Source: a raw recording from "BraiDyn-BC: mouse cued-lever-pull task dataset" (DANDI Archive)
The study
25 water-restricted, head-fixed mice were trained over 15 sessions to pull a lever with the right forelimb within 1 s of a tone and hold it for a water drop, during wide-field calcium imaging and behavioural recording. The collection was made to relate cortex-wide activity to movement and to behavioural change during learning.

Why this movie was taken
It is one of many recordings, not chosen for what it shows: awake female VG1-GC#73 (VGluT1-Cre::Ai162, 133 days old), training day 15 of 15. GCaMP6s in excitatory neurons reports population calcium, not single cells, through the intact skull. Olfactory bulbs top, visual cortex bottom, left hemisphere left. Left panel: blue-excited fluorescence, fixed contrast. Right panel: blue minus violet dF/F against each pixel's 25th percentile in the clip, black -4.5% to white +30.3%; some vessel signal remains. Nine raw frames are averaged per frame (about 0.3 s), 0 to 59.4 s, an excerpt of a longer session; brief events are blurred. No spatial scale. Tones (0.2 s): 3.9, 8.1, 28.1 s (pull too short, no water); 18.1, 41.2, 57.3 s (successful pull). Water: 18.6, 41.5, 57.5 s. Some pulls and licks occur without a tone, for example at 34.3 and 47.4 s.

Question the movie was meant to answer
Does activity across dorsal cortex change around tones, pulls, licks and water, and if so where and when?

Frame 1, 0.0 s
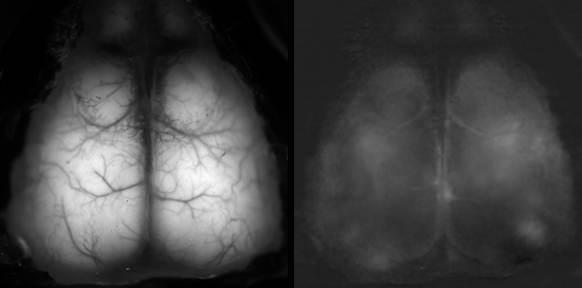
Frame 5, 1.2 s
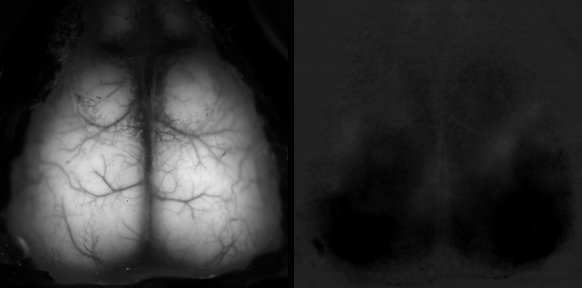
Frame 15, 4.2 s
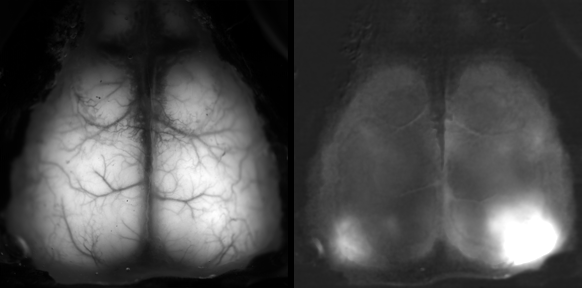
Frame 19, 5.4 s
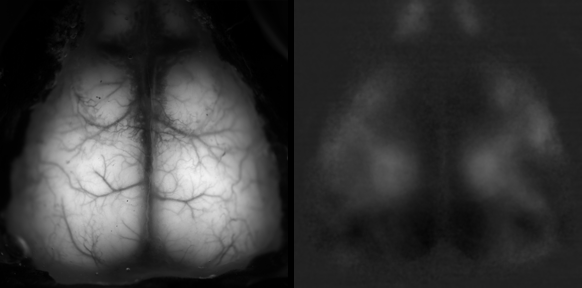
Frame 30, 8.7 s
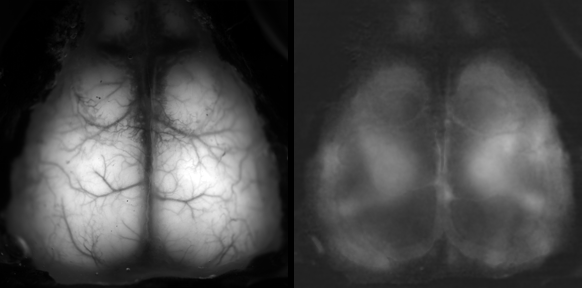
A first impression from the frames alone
Isolated very large posterior calcium event with a mirror partner, already rising before the first tone. Seen: at 4.2 s a large right posterolateral territory exceeds the display ceiling (30.3%), while the matching left site reaches about 20% and the rest of cortex rises only modestly. Notes put its start at 3.6 s, before the tone (3.9 s), and its loss over about 1 s. The same region is weakly active at 0.0 and 1.5 s, so a favoured site is suddenly recruited much more strongly. No other posterior event in the clip comes close in size, including around later tones and pulls. Established: reported aberrant synchronous events in some GCaMP lines are usually symmetric and anterolateral (PMC5604087), so this is a poor match. Inference: it could be a strong visual input, an internally generated burst carried to the other side by the callosum, or a focal hypersynchronous discharge.

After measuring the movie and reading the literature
Strong lopsided flash in visual cortex, probably ordinary
A brief, very bright burst of activity at the back right of one mouse's cortex, with a weaker mirror burst on the left, is real and unusually focal, but smaller bursts at the same spot occur in two other recordings of that mouse, one at rest, so it is more likely an extreme of its ordinary visual-area activity than a seizure-like event; the cause was not tested.

The tests that would decide the cause (full-session amplitude distribution, eye video, unaveraged frames, a field electrode) could not be run. What follows is one event in one mouse.

Near the back of the right hemisphere, as the first tone sounds, excitatory-neuron calcium flares. The corrected panel clips it; raw blue does not, and peaks 45% above baseline, with 21% at the left mirror site and a cortex median of 8%. Implied violet around the focus is flat, and motion of 0.14 px explains about 1%. Averaging could only have blunted it. It is not an artefact.

Onset before the tone is not shown: the last pre-tone frame is at the median of the trace and 18 of 198 steps are larger. The steep rise starts in the tone frame.

Is it a separate class? The evidence is divided. Against separation, the same spot flares more weakly in both other movies of this mouse, including at rest without tone, pull or lick (33% and 25%). Posterior maps of those rest events correlate 0.84-0.93 with this one, and widths overlap. In absolute amplitude it leads 57 right-site peaks by a modest margin, 39.7 against 32.5%. For separation, once whole-cortex activity is removed there is a clear gap, 31.3 against 17.2 points, and the larger rest event rode on much stronger global activity. Right dominance is a tendency only: 45 of 57 peaks, selected on the right trace, and barely present in the all-frame mean. Because of this I lowered my probability for an ordinary extreme from 72% to 62%.

Most of the right focus and all of the left overlap a V1-like territory, so lateral V1 or its border is as likely as lateral areas; without retinotopy this is inference. Callosal transfer is untested.

A tone response is unlikely: 0 of 5 other tones here and 0 of 13 on day 2 repeat it, although day 2 had no pulls. Unseen visual input or a saccade (20%) cannot be excluded. An interictal-like discharge (9%) is disfavoured by its single occurrence, its width, and the posterior, asymmetric site; published aberrant events recur at more than 0.1 Hz, favour anterolateral cortex and are nearly always symmetric, and the source paper reports none.

The nearest paper I opened, PMC6510533, already describes large bilateral ongoing fluctuations in awake mouse cortex, less symmetric in monocular V1. What remains new is one unusually focal, large example with unknown cause. Interest is low.

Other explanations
1. Unseen left-field visual input, eye-level light or saccade as a separate cause, about 20%. For: the event is a focal outlier; right visual cortex; the paper's left-eye stimulus activates right occipital cortex; saccades drive mouse V1 (PMC9534749, abstract opening only). Against: similar though weaker events at rest. Not testable without eye video. A skull-level light leak is excluded around the focus by flat implied violet.
2. Focal hypersynchronous (interictal-like) discharge, about 9%. For: largest focal excess of 57 peaks, with a gap; brief; mirror focus; no resolvable lag. Against: 1 such event in 3 clips of 60 s of this mouse, against more than 0.1 Hz in affected lines; width 0.76 s overlaps ordinary peaks; known events are mostly anterolateral, nearly always symmetric, and usually lower or infrequent in visual cortex; the source paper reports none in its animals. No LFP.
3. Tone or pull response, about 8%. For: the steep rise starts in the tone frame; the speaker is on the left. Against: 0 of 5 other tones here (baseline-subtracted maxima -3.6 to 10.8% against 31.6%) and 0 of 13 on day 2 (6.9% or less) repeat it. Day 2 had no pulls, so it does not test the pull.
4. Movement, haemodynamic or display artefact, about 1%.

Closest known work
NEAREST, opened: PMC6510533 (passages). Awake widefield imaging: large bilateral ongoing fluctuations, typically larger than unilateral visual responses, less bilateral in monocular V1. Same: visual territory, mirror partner, asymmetry. Different: a statistical description. Left as new: only the size and focality of one event (45% peak, 1 of 57), cause unknown.
PMC5604087 (opened, passages and one section): aberrant GCaMP events. Same: large, brief, occasionally in visual cortex; Slc17a7-Cre (VGluT1);Camk2a-tTA;Ai93 1 of 5 mice. Different: rate, anterolateral focus, near-symmetry; Slc17a7-Cre;Ai95 0 of 7. Ai162 is not in the table read.
PMC5550430 (opened, passages): picrotoxin-induced interictal events in V1, far larger than normal visual responses, with matching higher-area foci. Different: drug-induced, LFP-verified.
PMC5223162 (not opened; abstract opening): induced visual-cortex spikes that do not invade the opposite hemisphere.
PMC9534749, PMC10506534 (not opened; abstract openings): saccade responses in mouse visual cortex.

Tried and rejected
Violet jump: flat in unsaturated surroundings; the rise inside is affected by clipping. Light outside the brain: very dim pixels rise about 5% at 4.2 s and 8% at frame 179, several frames each, not specific. Tone-triggered averages: no repeat. Post-event dip: -6.2% against -4.1% elsewhere, mostly global. The above-half-maximum centroid moves about 15 px posteriorly over frames 13-16 while the peak pixel stays put; too coarse to call propagation. Site matching to other mice failed. Edge-driven peak location: rejected.
Processing: the 0.3 s averaging lowers and widens brief events and cannot create one, but it hides the lag and true onset. The right-panel subtraction clips the event; it is present in raw blue. The per-clip 25th-percentile baseline can shift amplitudes between clips, and 60 s excerpts under-sample rare large events, so the apparent isolation could partly be an excerpting effect.

